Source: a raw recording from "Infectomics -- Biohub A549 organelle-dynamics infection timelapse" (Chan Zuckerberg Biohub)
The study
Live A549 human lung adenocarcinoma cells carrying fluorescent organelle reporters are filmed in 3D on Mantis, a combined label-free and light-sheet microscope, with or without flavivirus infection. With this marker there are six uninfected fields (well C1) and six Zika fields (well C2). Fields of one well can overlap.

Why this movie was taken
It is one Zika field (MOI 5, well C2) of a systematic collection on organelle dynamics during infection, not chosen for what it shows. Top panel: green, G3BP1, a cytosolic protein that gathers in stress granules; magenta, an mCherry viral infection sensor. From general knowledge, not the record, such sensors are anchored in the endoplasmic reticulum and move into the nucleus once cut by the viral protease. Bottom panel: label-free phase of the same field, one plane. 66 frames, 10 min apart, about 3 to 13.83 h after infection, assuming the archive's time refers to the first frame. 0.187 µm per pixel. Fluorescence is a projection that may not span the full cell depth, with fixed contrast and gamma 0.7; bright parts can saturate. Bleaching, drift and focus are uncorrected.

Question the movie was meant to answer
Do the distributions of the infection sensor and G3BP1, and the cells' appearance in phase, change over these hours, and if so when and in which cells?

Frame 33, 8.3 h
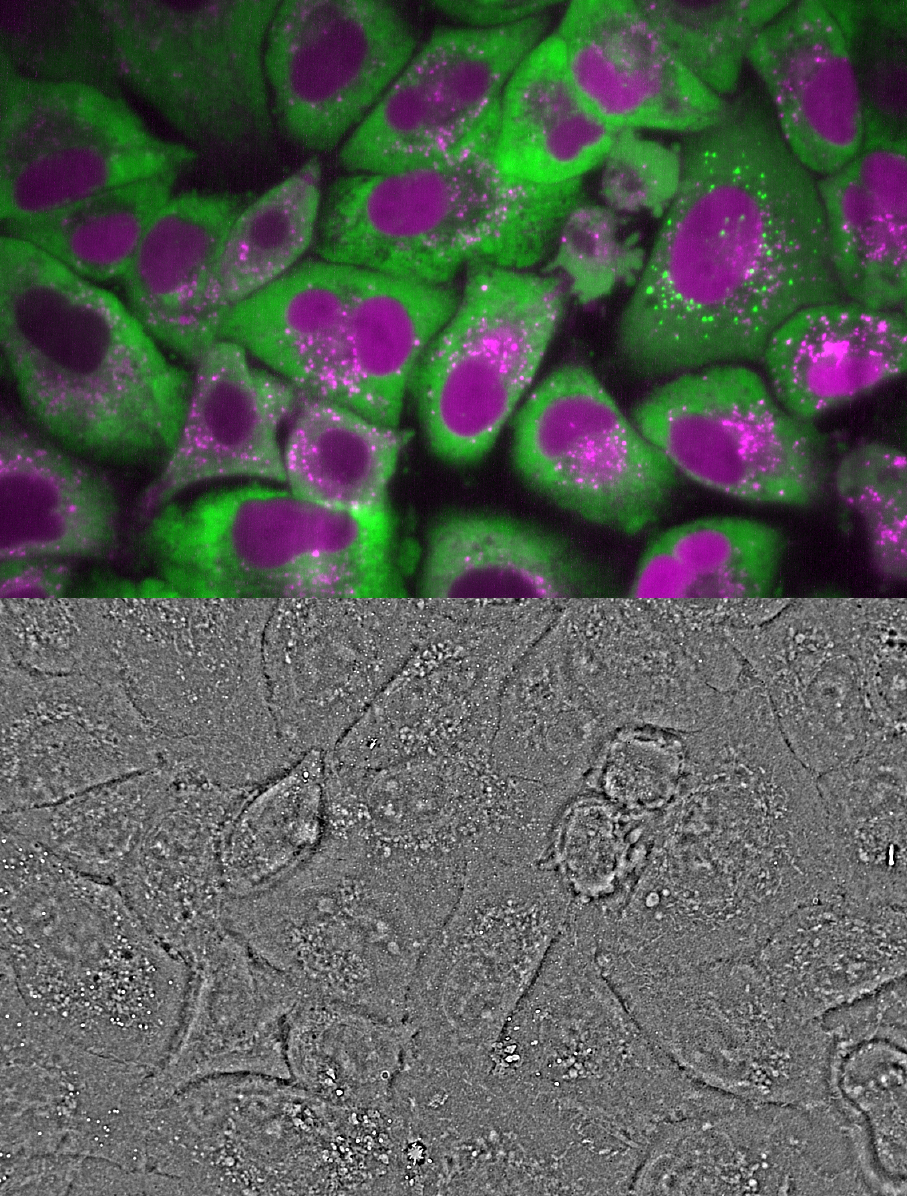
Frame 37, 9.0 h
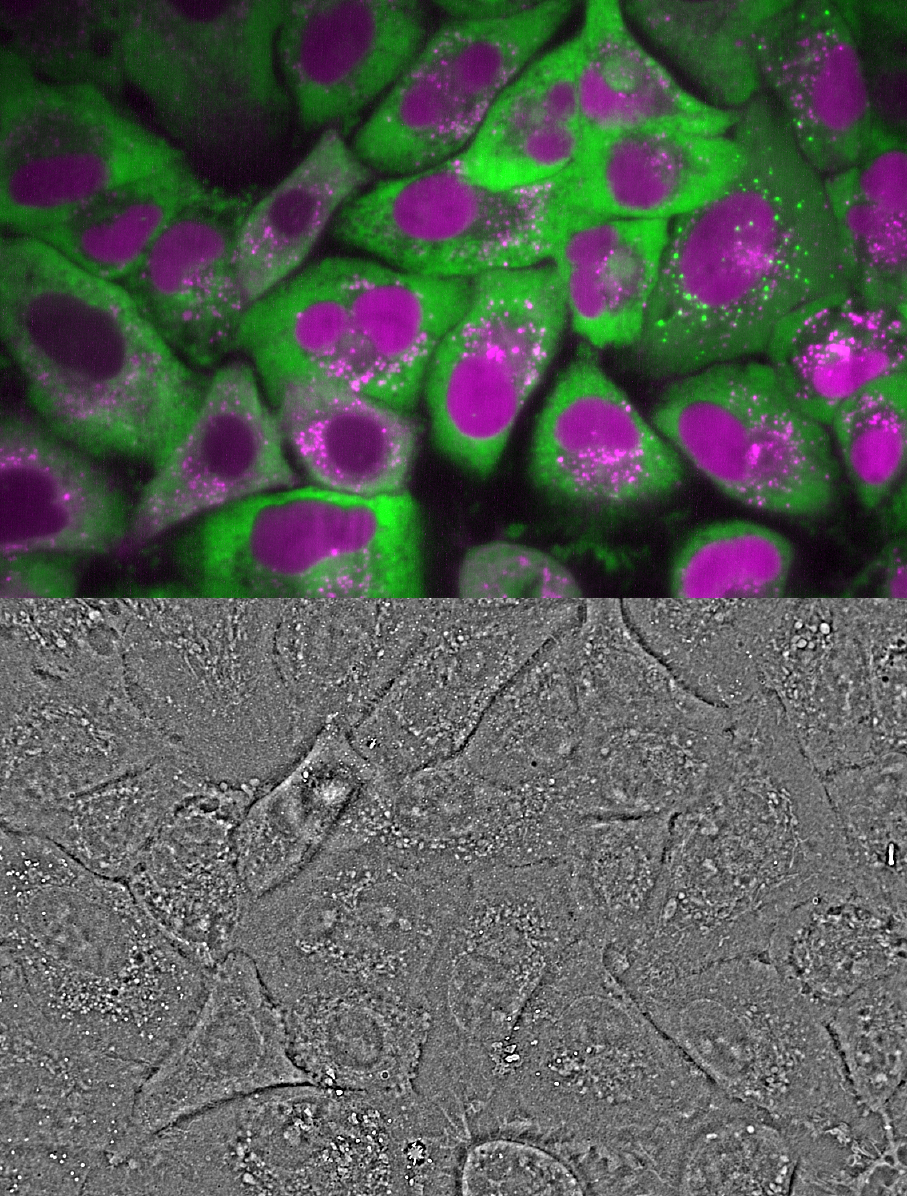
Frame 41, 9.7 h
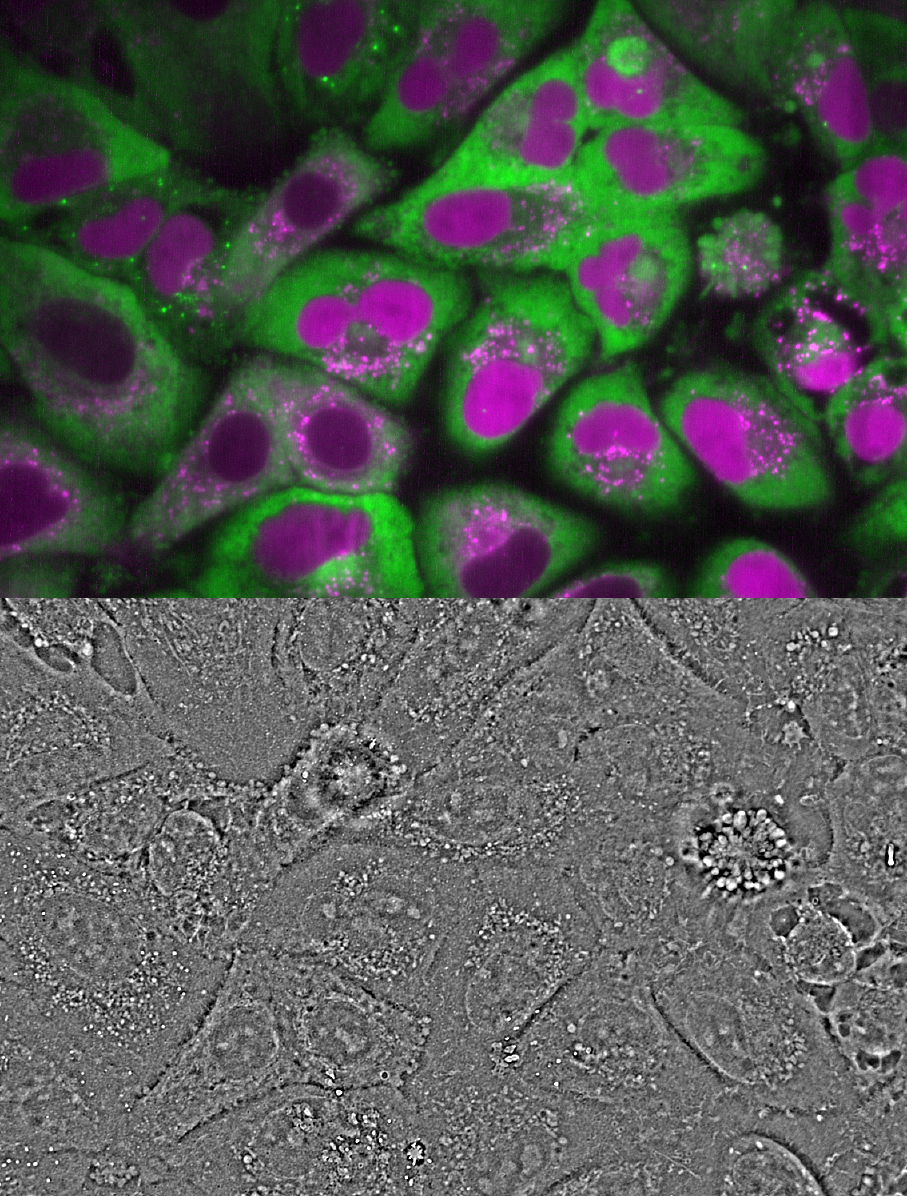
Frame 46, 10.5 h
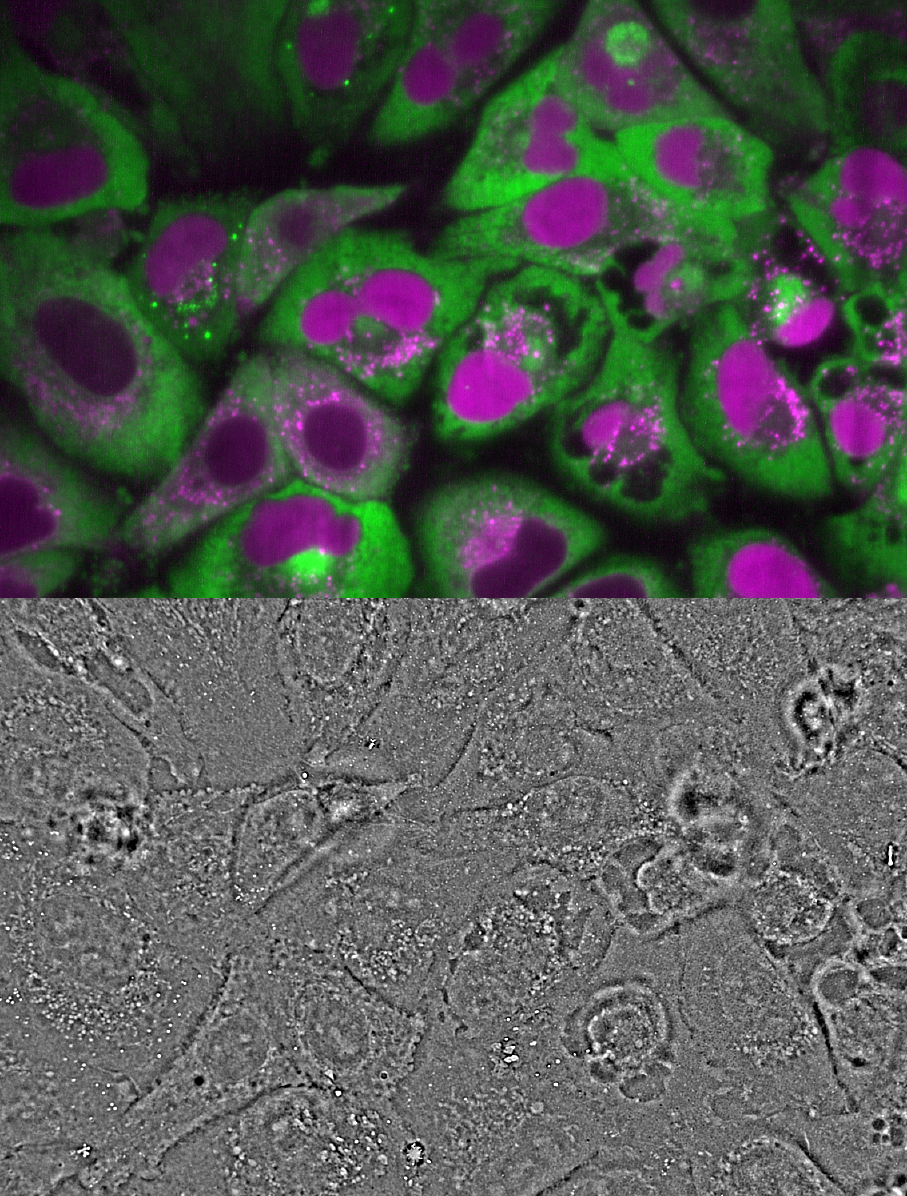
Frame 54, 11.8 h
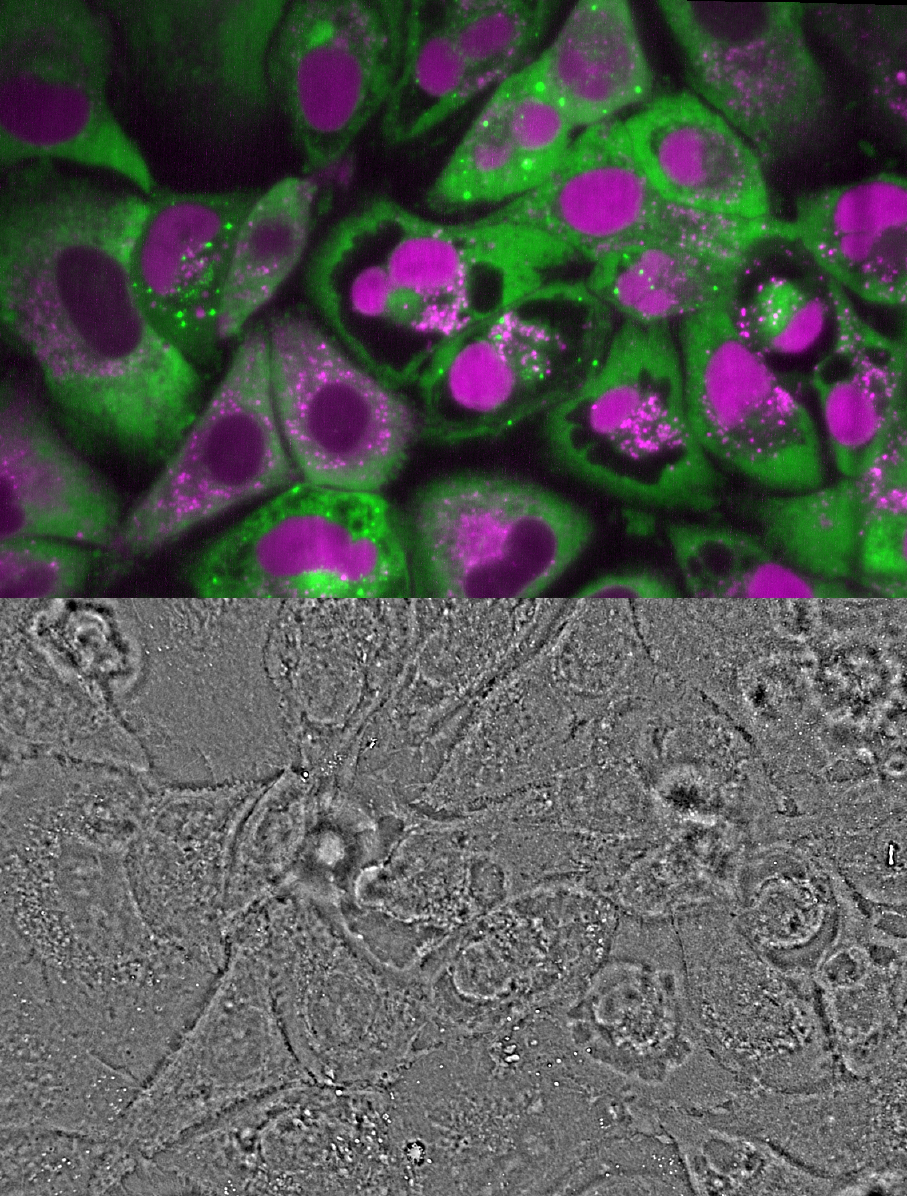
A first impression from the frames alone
A ring-like G3BP1 body beside the nucleus lasts about two hours, then vanishes within about one frame, leaving small granules. Seen: from roughly 8.7-9.5 h a rounded juxtanuclear G3BP1 feature sharpens, and at about 10.3-11.0 h it has a bright rim and dimmer centre. It persists to 11.3 h and is gone by 11.5 h, with a few small granules left. Its size and single position differ from the many small granules elsewhere. Inference: it could be a viral replication or convoluted-membrane zone that recruits G3BP1, an aggresome-like centrosomal compartment, or cytoplasm trapped by swollen membranes. The abrupt loss suggests dissolution or loss of an enclosing boundary rather than gradual turnover.

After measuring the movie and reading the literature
G3BP1 body beside infected nucleus forms, then disperses
In five Zika-infected lung cells the stress-granule protein G3BP1 gathered into one large body beside the nucleus, and in one of the five this body vanished within about two 10-minute frames while the cell lived on and small granules appeared.

What the body is cannot be settled here: there is no viral, ER or centrosome marker, no free cytosolic fluorophore and no z-stack.

Seen: in five cells with nuclear sensor, four in this movie and one in another field of the same well, G3BP1 forms one large body beside the nucleus. None was recognised in two other Zika fields or in two uninfected ones. Detector scores above 3 occur for four of the five; controls reach 2.18, but the fifth, D, scores only 2.13, and a non-body in this movie scores 2.62. Small bodies could therefore be missed elsewhere.

In cell A the patch starts dimmer than cytosol, doubles from 34 to 74 between 8.5 and 9.8 h, and exceeds the cell's own cytosol from about 9.5 h. It is about 7 um wide. The ring is weak: the centre is 10-20% dimmer at best, and three other bodies are brightest in the middle.

A's body loses a third of its excess by frame 51 and the rest by frame 52. The field stays steady in brightness and sharpness, but the cell retracts at frame 51, so a shift out of the projected depth in this cell alone is unlikely rather than excluded. Whole-cell signal is kept within 6% from frame 51 to 52, which favours dispersal; the gain outside the body exceeds its loss, and from 50 to 51 the outlined total falls 36% with area, so conservation is shown for one interval only. Small granules appear as the body goes. About 80 min earlier the nuclear sensor had spread through the cell; a link is untested.

The abrupt loss is one of five. Two bodies lasted until the cell died, one faded over about an hour, one persisted to the end.

Best reading: G3BP1 in an infection-associated juxtanuclear compartment, possibly the replication zone. The nearest paper opened, PMC6613768, already places G3BP1 with Zika double-stranded RNA and replication complexes in fixed cells. Perinuclear replication compartments growing in live cells are known. Left as new is the live course of G3BP1: growth in five cells and dispersal in one. Trapped cytosol remains plausible for the vacuolated cells B, C and E; in A the body exceeds the cytosol and phase shows no boundary. A centrosomal inclusion is open.

The idea of a G3BP1 pool competing with granules fits A, D and E by eye, but B holds both at once, and nothing was counted. A dsRNA or NS3 stain and a free fluorophore would decide.

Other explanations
1) Aggresome or centrosomal inclusion: fits single copy and nuclear indent in 5 of 5; loss within two frames in A argues against an insoluble aggregate, but B-E show no such loss. About 20%.
2) Cytosol trapped by membranes or vacuoles: fits B, C and E, which lie in vacuolated or cleared cells. Against, in A: the body rises from 34 to 74 and exceeds the cell's own cytosol, and phase shows no boundary. A sealed pool could explain the contrast after frame 44, when the cytosol had dimmed. About 15%.
3) Thick region in projection: without a free cytosolic protein or z-stack it is untested; repeats beside nuclei of different shape argue against it. About 5%.
4) Loss by movement out of the projected depth: the field is steady, but cell A retracts at that moment, so a shift in this cell alone is not excluded; the rise in the rest of the cell argues against it. About 8% for the loss.
5) One giant stress granule or RNA condensate: about 7 um and mottled; in B small granules coexist with the body. Not excluded, and may overlap with the main reading.

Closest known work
Nearest opened: PMC6613768: fixed Huh7 cells, ZIKV MOI 5, one day; G3BP1 colocalises with dsRNA and E protein and is isolated with replication complexes (text and captions of Figs 5 and 6; images not seen). Same: G3BP1 at ZIKV replication sites. Differs: fixed cells, no time course, no single large body described in the passages read. What is left as new: the live growth of the body in 5 cells and its loss in 1.
PMC10754076 (abstract; opened, but only one introductory passage returned): live imaging of perinuclear flavivirus main replication compartments. Same: ER clusters growing and converging near the nucleus. Differs: no G3BP1 in what I read; not a full check.
PMC10830107 (opened in part): G3BP1-dependent condensation of ZIKV and WNV RNA linked to disrupted replication organelles.
Abstracts only: PMC5915449, perinuclear ZIKV factory; PMC12282152, arterivirus recruits G3BP1; PMC5066959, rabies stress granules near factories.

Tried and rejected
A first blob detector was unspecific (598 hits in the main movie). A stricter one run on all 66 frames still fires on ordinary thick cytosol in every movie, so absence in controls rests on scores above 3 plus one 16-frame sheet per movie; small bodies like D could be missed in controls and in the other Zika fields. Body B's radial profile (off-centre) and the frame 53 cytosol ROI (outside the cell, 8.3) are not used. Cytosol ROIs were placed by hand at differing spots. Not run: granule counts, sensor-positive cell counts, z-stack, free-fluorophore control. In my first version I wrote that D and E weakened the store idea; their granules fade as the body grows, and it is B that speaks against it.

